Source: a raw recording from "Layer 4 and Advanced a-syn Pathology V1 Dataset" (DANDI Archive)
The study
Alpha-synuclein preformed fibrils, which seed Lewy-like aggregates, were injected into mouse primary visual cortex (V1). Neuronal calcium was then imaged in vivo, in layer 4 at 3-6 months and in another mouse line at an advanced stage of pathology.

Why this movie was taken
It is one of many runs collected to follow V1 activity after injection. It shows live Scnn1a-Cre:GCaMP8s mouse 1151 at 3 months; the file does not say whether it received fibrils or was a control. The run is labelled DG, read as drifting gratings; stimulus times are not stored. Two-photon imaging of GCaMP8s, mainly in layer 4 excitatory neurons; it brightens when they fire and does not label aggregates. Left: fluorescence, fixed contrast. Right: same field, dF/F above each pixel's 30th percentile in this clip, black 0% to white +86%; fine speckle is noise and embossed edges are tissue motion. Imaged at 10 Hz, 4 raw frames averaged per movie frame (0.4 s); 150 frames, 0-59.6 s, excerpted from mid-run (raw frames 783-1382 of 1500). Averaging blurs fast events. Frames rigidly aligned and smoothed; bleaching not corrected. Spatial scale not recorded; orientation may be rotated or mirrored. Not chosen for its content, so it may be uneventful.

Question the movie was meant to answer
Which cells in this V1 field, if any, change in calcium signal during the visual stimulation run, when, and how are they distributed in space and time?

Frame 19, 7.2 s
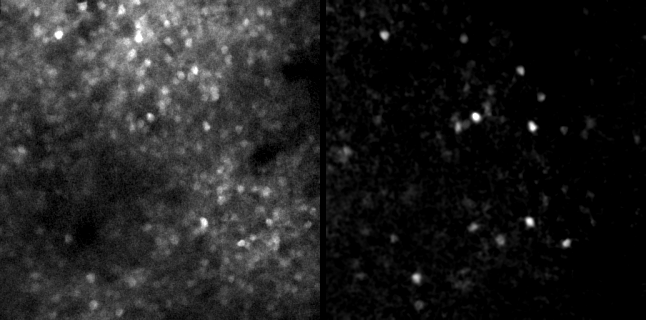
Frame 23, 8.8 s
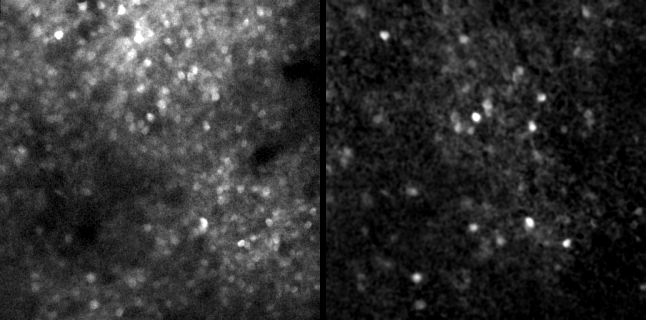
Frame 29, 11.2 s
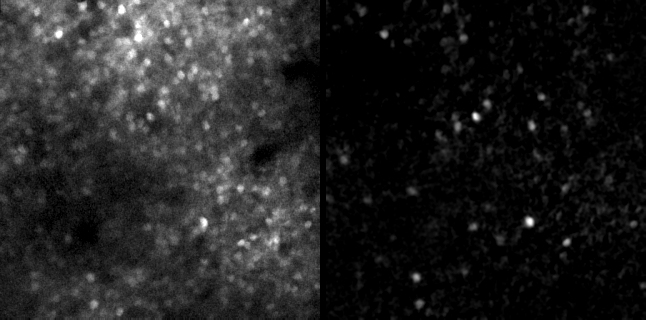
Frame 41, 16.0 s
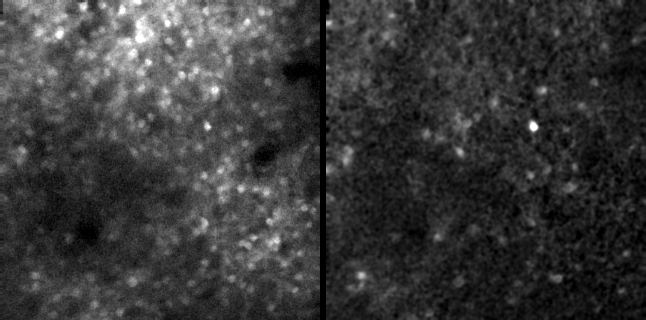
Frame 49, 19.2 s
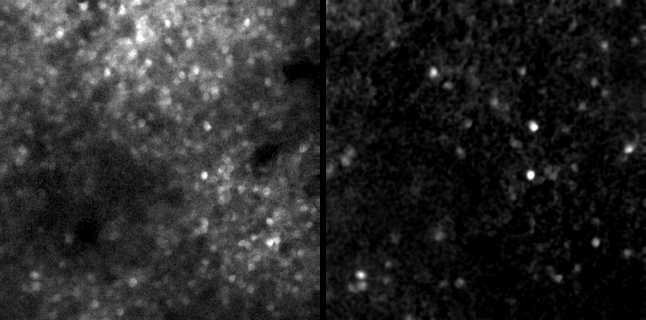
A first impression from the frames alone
Much of one ensemble seems to fire, give way to another, then return about 12-14 s later. Seen: comparing 8.8-11.2 s with 20.4-23.6 s, bright sites coincide to within about a soma width. They include the row of patch neurons, the central neuron, two upper-central cells, the strong cell below the patch and its lower-right neighbour, a small cell left of it, and a lower-left soma. The 16-19.2 s ensemble is more distinct, sharing mainly the central neuron. The notes stress turnover and do not report this return. Established: mouse V1 cells are often orientation tuned and the same cells can recur in spontaneous assemblies. Inference: a repeated or similar grating, or an internally favoured recurrent assembly, could recall the pattern. Caveat: both windows are high-drive moments when many cells are visible.

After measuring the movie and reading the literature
Half a cell group reappears seconds later
In one mouse visual cortex recording, 17 of 37 nerve cells active around 9-11 seconds were active again around 20-24 seconds, 13 of them after a quiet gap, but mixed with cells still active from the time between and newly active ones; why they came back could not be tested.

What caused the return cannot be tested: stimulus times and behaviour are absent, and the same cells could not be matched in another run. What can be tested is whether cells came back, and a partial return is there.

I recovered linear fluorescence, corrected residual motion and extracted 187 neuropil-subtracted regions. The pattern at 8.8-11.2 s (A) correlates 0.53 with that at 20.4-23.6 s (C), but 0.11 with 16-19.2 s (B). This survives thinning, rank correlation, removal of the central cell and use of the unsubtracted right panel. Of 37 A cells, 17 are active in C, and 13 of these were off in B. Their mean signal peaks 12.8 s apart with near-baseline values between. After removing close neighbours, 12 such cells remain, against 1.75 expected from per-cell time shifts. The rate-and-volley-matched shuffle the reader asked for gives 20.7 shared cells against 30 observed, p=0.005. Because the windows were picked by eye, I also searched every window: p=0.003-0.008 by cell count over 1,000 shuffles. By correlation, however, free-window tests are not significant (p=0.80, 0.33 and 0.10).

"Give way, then return" is too neat. Twenty of 37 A cells stay off, 14 of 27 B cells are still on in C, and 20 of 47 C cells belong to neither. The central neuron never goes off, the third patch cell returns weakly, and the bright spot below the patch in C includes a neighbour silent in A. No other opened movie (0 of 5) shows a robust return of this kind. Frame averaging cannot produce bouts 12 s apart, but the excerpt leaves only one return to judge.

A 4 s brightness rhythm appears in 3 of 4 grating runs, marginally here, and in neither spontaneous run. I infer a 4 s stimulus period. Layer 4 cells respond broadly to gratings (PMC7092962), so a same or similar grating recruiting overlapping cells is the simplest account, about 50%. Against it, the first bout outlasts one period and no fixed stimulus cycle appears. Arousal is the main rival: image stability dips at C. A similarly unsteady, active moment at 37-40 s does not recall the pattern, though stability separates the windows poorly.

The nearest paper I opened describes grating-tuned V1 ensembles with known stimulus times (PMC11015011). What remains here is one layer 4 instance without them. Injection status is unknown, so nothing bears on alpha-synuclein. Real, partial and ordinary.

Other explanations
1. Arousal or locomotion re-engaging the same cells, about 25%; not testable without behaviour. For: image stability falls in C and correlates with population activity (r -0.73; -0.43 on ROI-free pixels). Against: Q (37-40 s) has similar stability (0.942; A 0.944, C 0.939) and raised activity, but A-Q r = -0.15 and C-Q -0.20. B is also active at 0.946, so stability does not separate the windows well.
2. Internally favoured recurrent assembly, about 12%; needs a cell-matched spontaneous run, which failed. For: synchronous return. Against: nothing requires it.
3. Chance coincidence of slow bouts, about 10%. For: free-window correlation measures not significant (p=0.80, 0.33, 0.10); no robust repeat in other movies. Against: free-window count p=0.003-0.008; fixed windows p=0.0005 and 0.005.
4. Neuropil, motion or focus artefact, about 3%. Against: stable to neuropil weight, thinning and registration, and present in the right panel.

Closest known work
Nearest: PMC11015011 (opened, passages): layer 2/3 V1 of awake mice, gratings in eight directions randomly repeated; orientation-selective ensembles found from population patterns. Same: groups of V1 cells co-active across a grating run. Differs: layer 2/3, known stimulus times, many repeats, no fibrils. Left as new: only a single layer 4 instance, without stimulus times.
PMC8376248 (opened): layer 2/3 V1, ensembles by frame similarity with shuffle controls, spontaneous and evoked, over weeks; differs in layer, timescale and single-direction grating.
PMC7092962 (opened): layer 4 cells respond widely to gratings with broader tuning; does not test recurrence in the passages read.
PMC8643497 (opened): striatal fibril seeding, S1 layer 2/3, raised activity and whisking-linked synchrony; no ensemble return in the passages read.
PMC4338011 (not opened; summary): V1 ensemble calcium patterns awake and under anaesthesia.

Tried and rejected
Tests needed but not possible: alignment to grating identity (no times), behaviour, the full 150 s run, a cell-matched spontaneous run. Tests run: circular shift, rate-and-volley-matched shuffle, free-window search. Rejected: a strict stimulus cycle; the apparent return in rec_16239379. Matching templates into the spontaneous run: A and AC not above shuffle (0.18 against 95% 0.21; 0.23 against 0.23), C, P and Q slightly above, but alignment failed (r 0.16), so none counts. Other grating run of this mouse: registration r 0.23 with an implausible shift. First registration script failed on a library argument and was rerun.

